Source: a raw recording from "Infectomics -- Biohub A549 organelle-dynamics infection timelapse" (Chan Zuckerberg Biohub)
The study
Live human lung adenocarcinoma cells (A549) carrying fluorescent reporters are imaged in 3D over time on Mantis, a combined label-free and light-sheet microscope, with or without virus. With this marker the archive holds 45 dengue fields (five wells) and 9 uninfected fields (one well).

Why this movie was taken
It is one field of that collection, made to record organelle dynamics during infection; it was not chosen for what it shows. Dengue virus was used at MOI 5. Left: fluorescence, green = TOMM20 (mitochondria), magenta = pAL40 (viral infection reporter). The record does not explain pAL40; from general knowledge, such flavivirus sensors are anchored in the endoplasmic reticulum and move into the nucleus once cut by the viral protease. Right: label-free phase of the same field, one plane. 67 frames, 30 min apart, about 4 to 37 h after infection; 0.227 µm per pixel. Frames 26, 32, 37 and 47-48 are empty (black). Fluorescence is a projection that may miss part of the cells' depth, shown with gamma 0.7 and fixed contrast; the brightest parts can saturate. Bleaching, drift and focus are uncorrected.

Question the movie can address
Do the reporter's location and brightness, the mitochondria and cell shape change over these hours, and if so when and in which cells?

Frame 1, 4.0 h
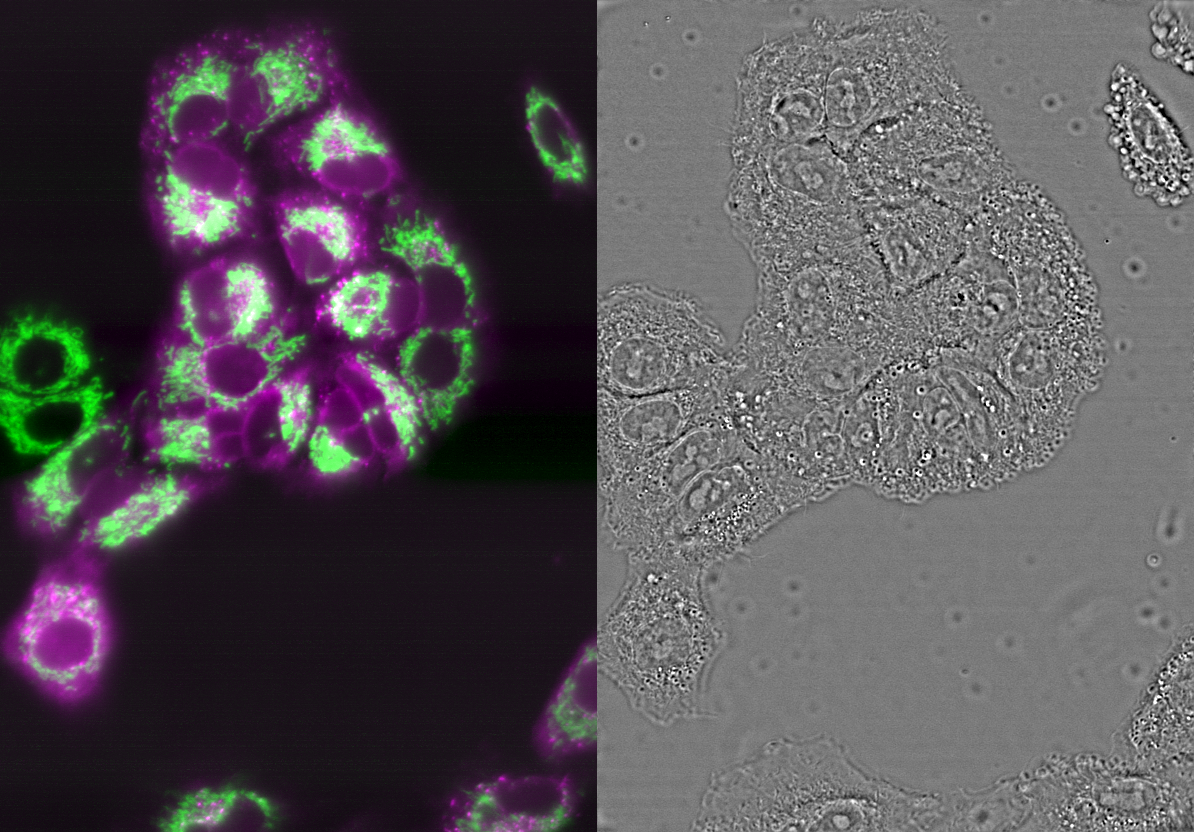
These are A549 cells, a lung epithelial tumour line, growing as a cohesive island with a few cells apart from it. TOMM20 sits in the outer mitochondrial membrane, where it receives imported proteins, so it outlines the mitochondrial network. Dengue virus enters by endocytosis, and its genome is translated at the endoplasmic reticulum (ER) into a polyprotein that the viral NS2B-NS3 protease helps cut. If pAL40 works like published flavivirus sensors, which tether a nuclear-targeted fluorescent protein to the ER through a protease site (PMC9640912), that protease would release it to enter the nucleus. The experiment asks when this happens in each cell, and whether mitochondria and cell shape change with it.

At 4 h the cells look healthy: they are flat and spread, with clear nucleoli and thin margins. Their mitochondria form dense thread networks around the nucleus, often massed on one side. Most cells hold pAL40 in the cytoplasm, at the nuclear rim and in puncta, which fits ER and related membranes, with only a dim nuclear haze. The two neighbours at the island's left edge show almost none, so they could not report infection. A small isolated cell is dim but has a faint rim and puncta, so it may still be able to. One cell below the island is brighter, including over its nucleus; high expression, or signal projected from above and below, is likelier than cleavage this early, but later frames must decide.

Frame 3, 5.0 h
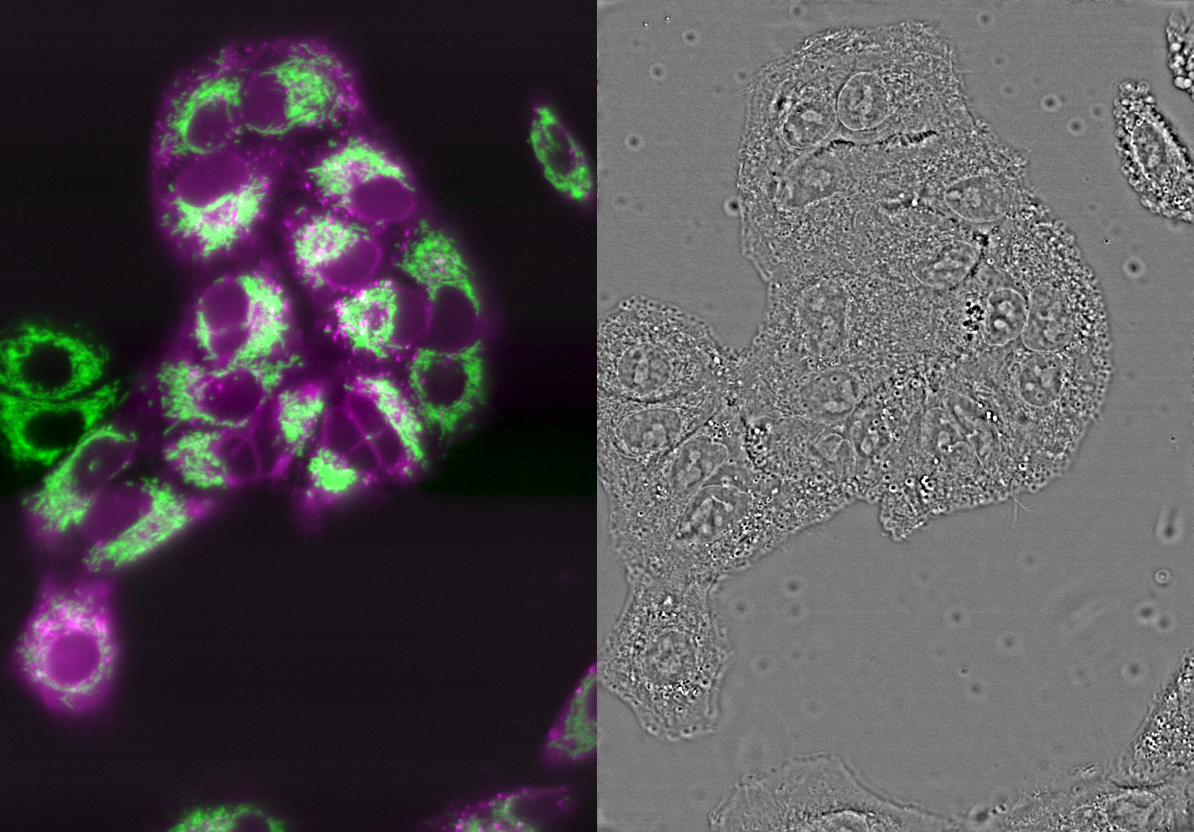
The infection sensor gives no sign of cleavage yet: pAL40 stays at nuclear rims and in cytoplasmic puncta, with no cell gaining nuclear signal. In the crowded lower part of the island it traces thin lines across and between nuclei, probably nuclear envelope folds or closely apposed envelopes, which strengthens the ER-anchored reading. The bright cell below the island remains bright over its nucleus without a clear rise, so high expression still fits best. The two left-edge cells remain nearly pAL40-negative.

What changes is ordinary motility. The island's cells shift against one another without separating, and their nuclei and mitochondria move with them. In one central cell, the mitochondria that overlapped the nucleus at 4 h now sit mostly beside it, probably through nuclear movement or rotation. TOMM20 threads remain extended, without evident fragmentation. By 5 h the lower margin has pushed out a small lobe, probably an actin-driven protrusion. None of this points specifically to infection.

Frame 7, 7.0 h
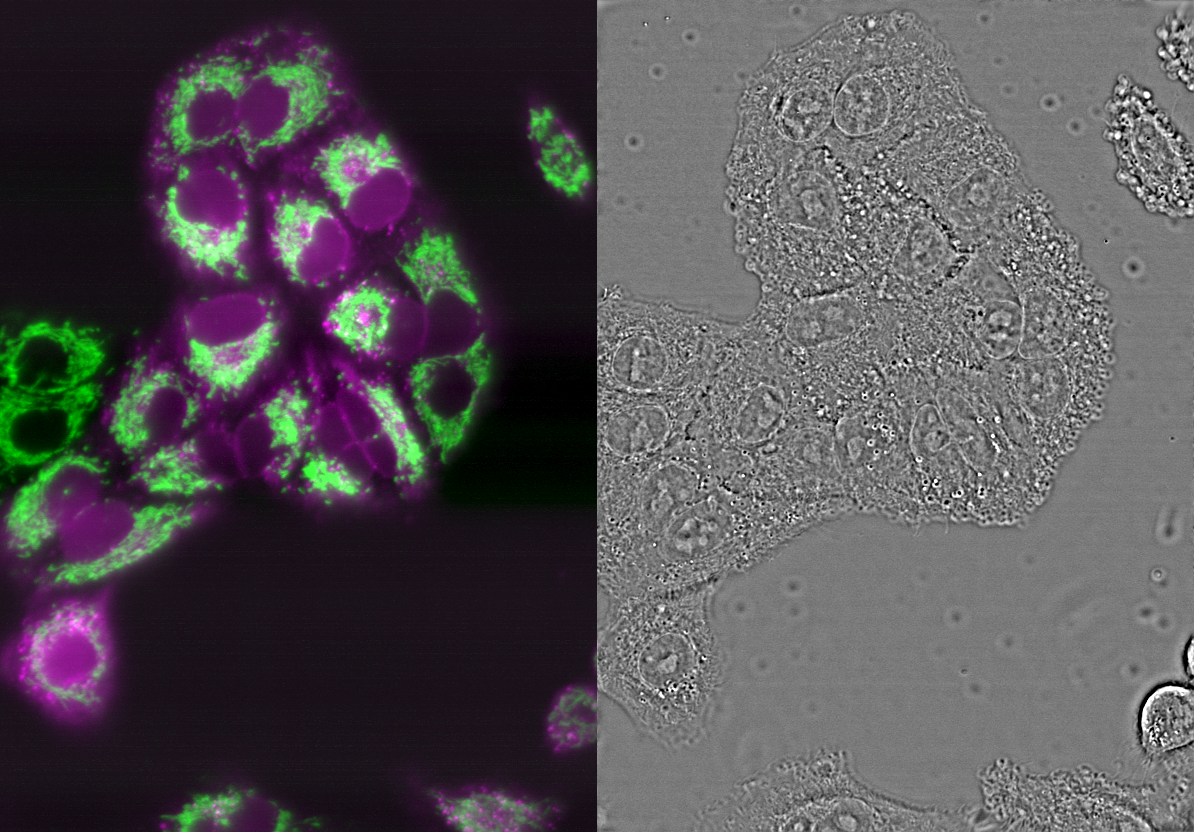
One cell divides, others rearrange, and the first hint of sensor activation appears. At the lower right border a cell that was spread at 6.0 h is a sphere held by retraction fibres at 6.5 h, and by 7.0 h two rounded cells touch in its place. That speed, the fibres and the doubling mean mitosis rather than detachment or death. Most of this division lies outside the view.

In the lower left pair of cells, pAL40 starts to accumulate over the nuclei: the signal there was steady to 6.0 h and is roughly a quarter to a half stronger by 7.0 h, while the cytoplasm does not brighten. Cleavage could explain it, but it is one modest rise in two overlapping nuclei, so the next hours must confirm it. The upper and central nuclei show little or no sustained rise and keep distinct rims. The left-edge cells remain nearly pAL40-negative.

Near the island's left notch, one central cell's nucleus turns and its mitochondrial mass swings from beside it to below, mostly by 6.5 h. Its lower neighbour slides toward the left-edge pair and the notch becomes shallower, as expected when cells crawl while keeping their junctions. The lower lobe seen at 5 h is gone by 7 h, so it was a transient protrusion. TOMM20 networks remain threadlike.

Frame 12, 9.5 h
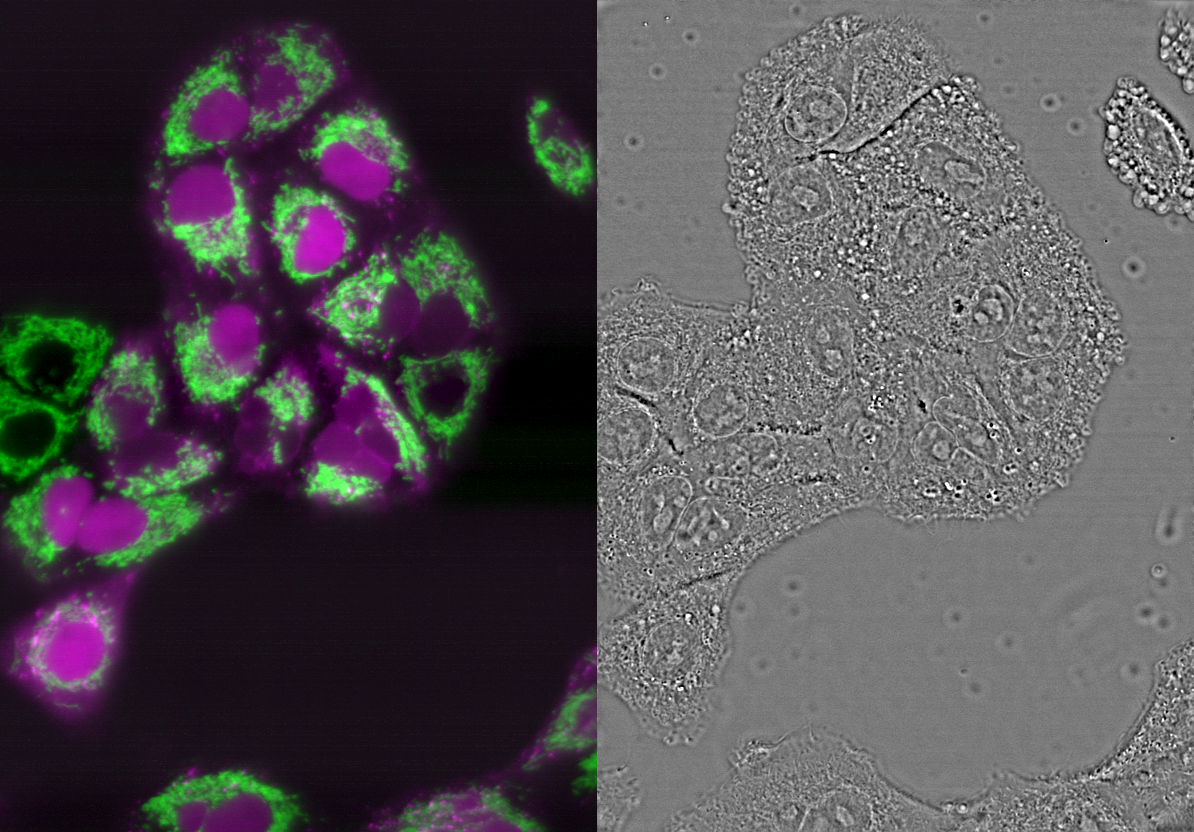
PAL40 now builds up in the nuclei of many cells, the first convincing sign of sensor activation. The lower left pair goes first: its nuclei are evenly filled by 8.0 h, about twice their brightness at 4-6 h, and outshine their thinning cytoplasmic signal. The upper central cell overtakes them in brightness, rising steeply from about 8 h and filling smoothly by 9.5 h, while the notch and upper right cells reach about the level of the lower left pair by 9.5 h. Right-edge nuclei and several lower ones change little, so a field-wide imaging shift is unlikely. In earlier work a similar sensor began to enter nuclei about 8 h after dengue infection (PMC9640912), close to the timing here. If pAL40 works the same way, viral protease is probably releasing it, with timing set by each cell's viral load and translation. The bright cell below the island also gains nuclear relative to cytoplasmic signal, so high expression alone now explains it less well.

Mitochondria remain threadlike in activated and dim cells alike; they move with their nuclei. At the lower right border the rounded daughter in view re-spreads from 7.5 h with its sister partly visible above it, as expected after division. Its pAL40 is still in puncta and only weakly nuclear.

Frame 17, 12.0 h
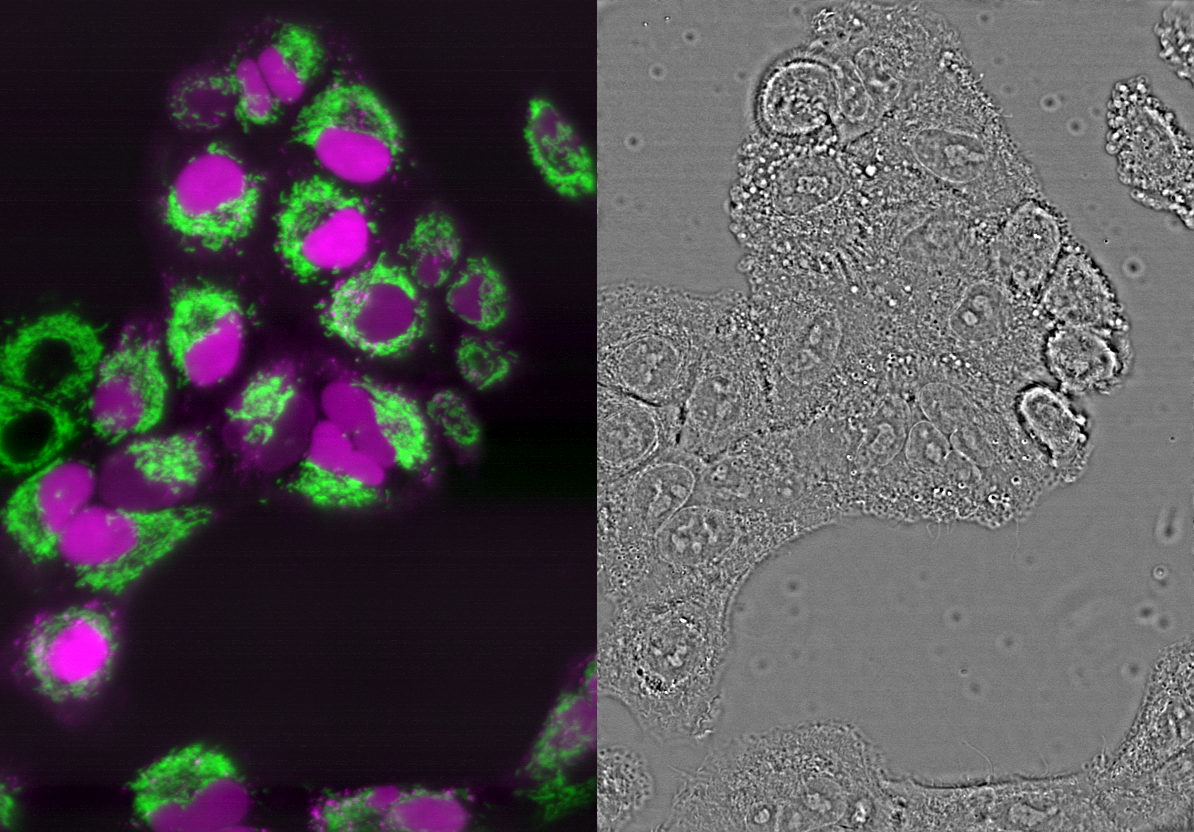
Cleaved pAL40 keeps accumulating in nuclei while several cells divide. The upper central nucleus still leads within the island, and the upper left and notch cells brighten too. In the bright cell below the island, cytoplasmic signal falls as its nucleus intensifies to become the brightest in the field, so the sensor is moving between compartments, as expected if viral protease is freeing it from the ER. The left-edge pair stays dark.

Infection has not yet blocked the cell cycle. A top cell has become two small rounded daughters by 10 h, and both have pAL40-filled nuclei by 10.5 h. One right-edge cell is a sphere at 11.5 h, and its lower neighbour follows; by 12 h they have become four small cells. The top left cell has now rounded and its nuclear pAL40 has dispersed, probably through nuclear envelope breakdown at mitosis rather than loss of activation. Smaller daughter nuclei may concentrate the reporter, so their brightness is weaker evidence of cleavage.

TOMM20 stays threadlike in strongly activated interphase cells; its compact, dim pattern in dividing cells fits mitosis.

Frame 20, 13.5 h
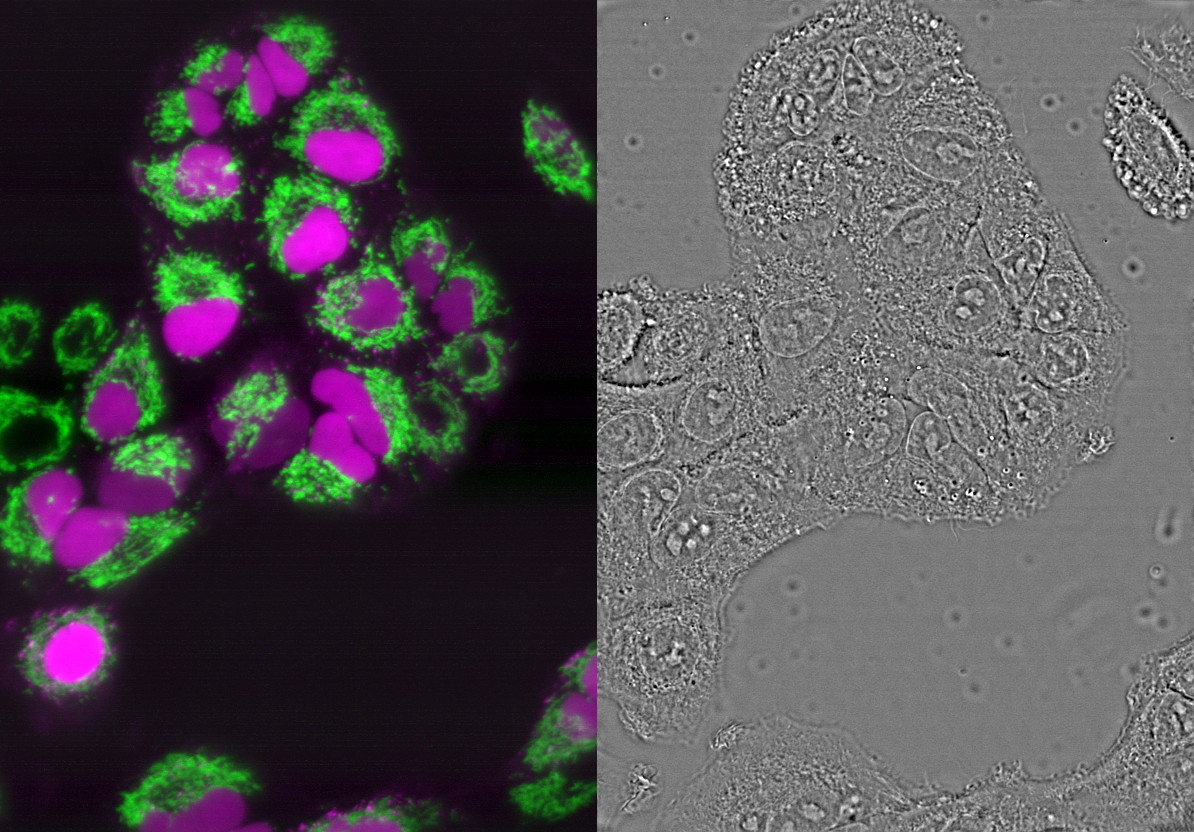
Cell division continues alongside sensor activation and now reaches the dark left-edge pair. The upper of the two rounds up by 13 h, with a dense central band that looks like a metaphase plate, and has two small daughters by 13.5 h. Its mitochondria become short and punctate around the chromosomes, as is common in mitosis, then form rings in the daughters. Both daughters lack pAL40, so they cannot reveal whether they are infected.

The top left cell has divided by 12.5 h and its daughters' nuclei refill with pAL40. This supports dispersal at envelope breakdown, followed by nuclear re-import of sensor that was probably already cleaved. The four right-edge daughters have flattened; the upper two hold pAL40 in their nuclei while the lower two remain dim, a split probably inherited from their mothers.

The notch cell's nucleus keeps brightening. The upper left nucleus dims as TOMM20 threads cross it from 13 h, through overlap, nuclear deformation or perhaps early mitosis. Networks in other strongly activated cells remain threadlike.

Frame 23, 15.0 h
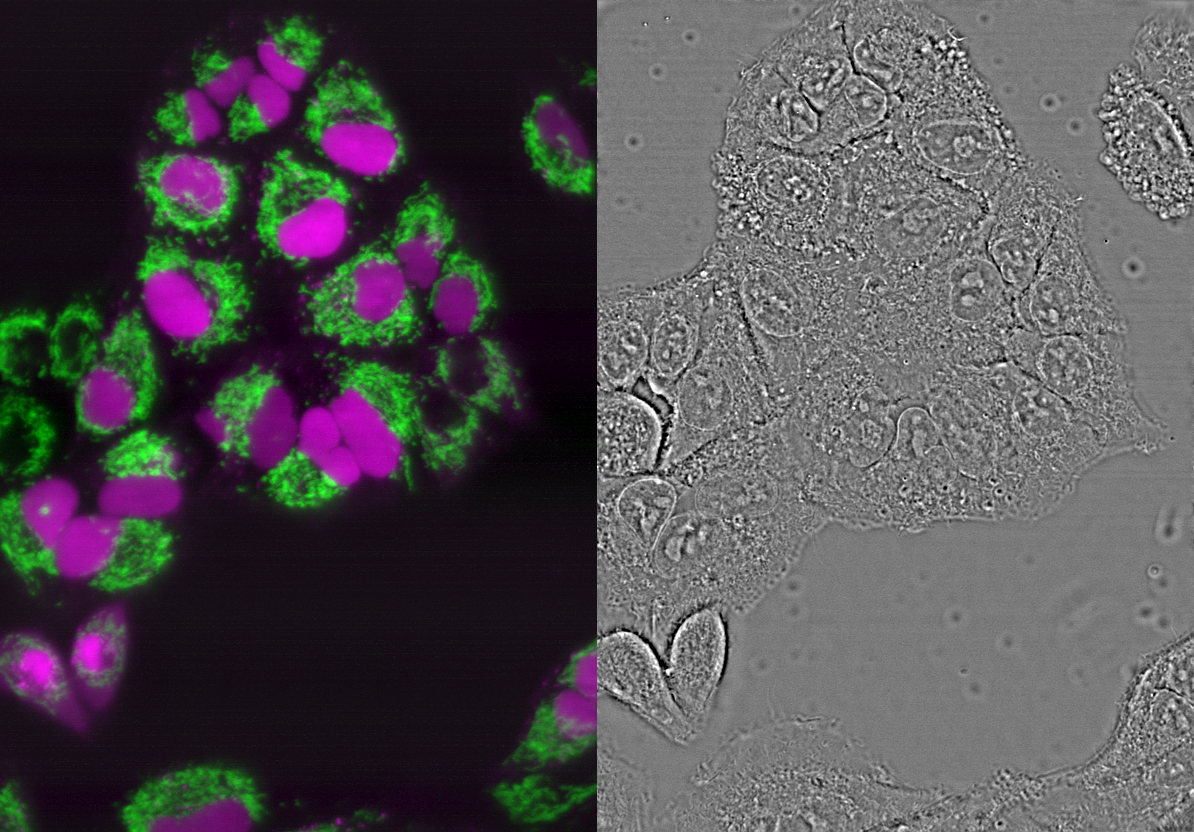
The brightest sensor-positive cell, below the island, divides, showing that sensor activation does not stop mitosis even here. At 14.0 h pAL40 still fills its nucleus. By 14.5 h the cell has rounded, pAL40 has spread through the cytoplasm and TOMM20 looks granular, as expected after nuclear envelope breakdown. By 15.0 h two daughters are concentrating pAL40 in their nuclei again, with some still cytoplasmic. Such rapid return suggests a soluble pool carrying a nuclear import signal, so the sensor was probably already cleaved.

In the left-edge group, the undivided lower cell has rounded at 15.0 h, probably entering mitosis, while its neighbour's daughters flatten. The upper left nucleus is whole and more evenly filled as its overlying mitochondria clear, so overlap explains its dimming better than early mitosis.

The isolated cell to the right gains a distinct pAL40-filled nucleus from 14.5 h, perhaps late activation, although mitochondria moving off it may unmask signal. Interphase networks remain threadlike.

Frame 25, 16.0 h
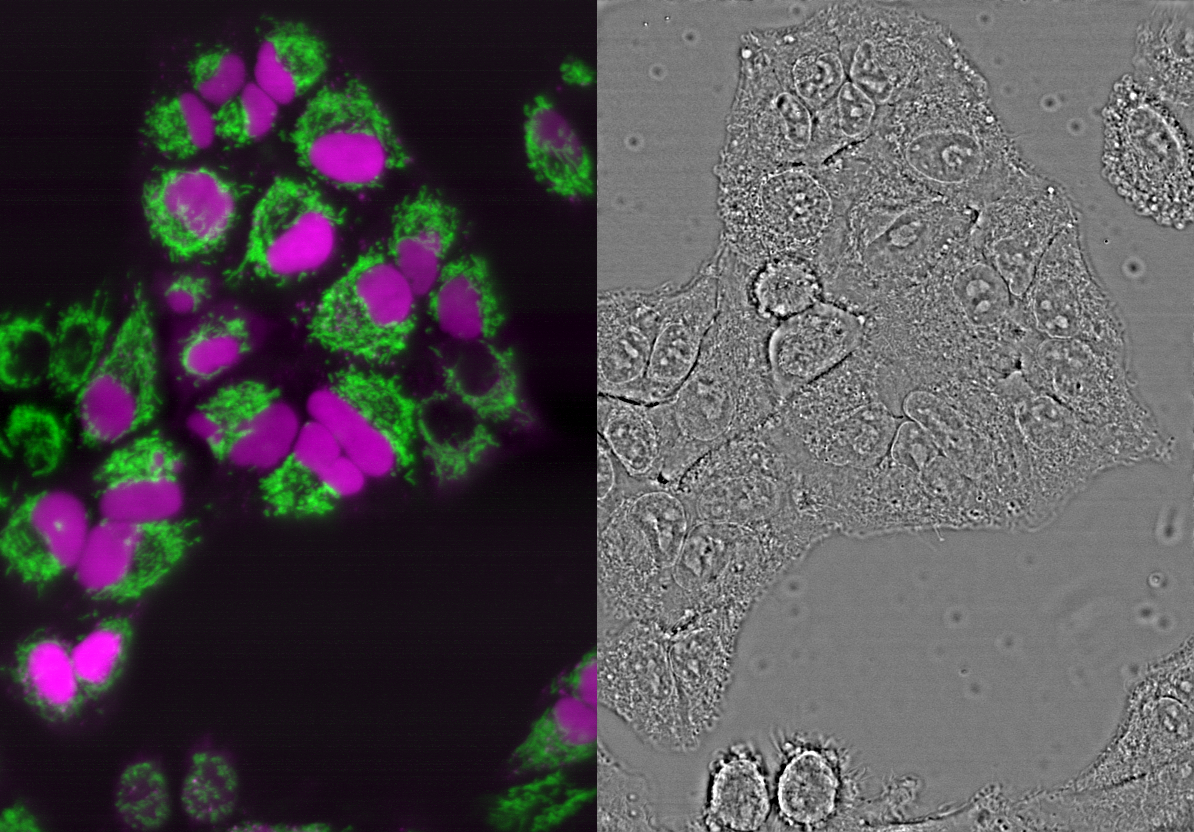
Two more sensor-positive cells divide, so viral protease activity, if that is what pAL40 reports, still has not blocked mitosis. The notch cell has rounded by 15.5 h, with a chromosome-like band at its centre, its pAL40 spread through the cell and its TOMM20 network pulled into a crescent. By 16.0 h it has become two daughters, with pAL40 already concentrated in the lower one's nucleus. The upper daughter is still round and rough-surfaced; it looks smaller in fluorescence, perhaps because the projection misses part of its height, though unequal division is possible.

The cell at the bottom edge follows the same course: its filled nucleus disperses as it rounds at 15.5 h, and at 16.0 h its two spherical daughters hold only dim, diffuse pAL40 and granular TOMM20, probably before nuclear import resumes.

The bright daughters below the island have completed that step: by 15.5 h they have flattened and their pAL40 is almost entirely nuclear. The lower left-edge cell has probably divided too, and remains pAL40-negative. Interphase mitochondria stay threadlike.

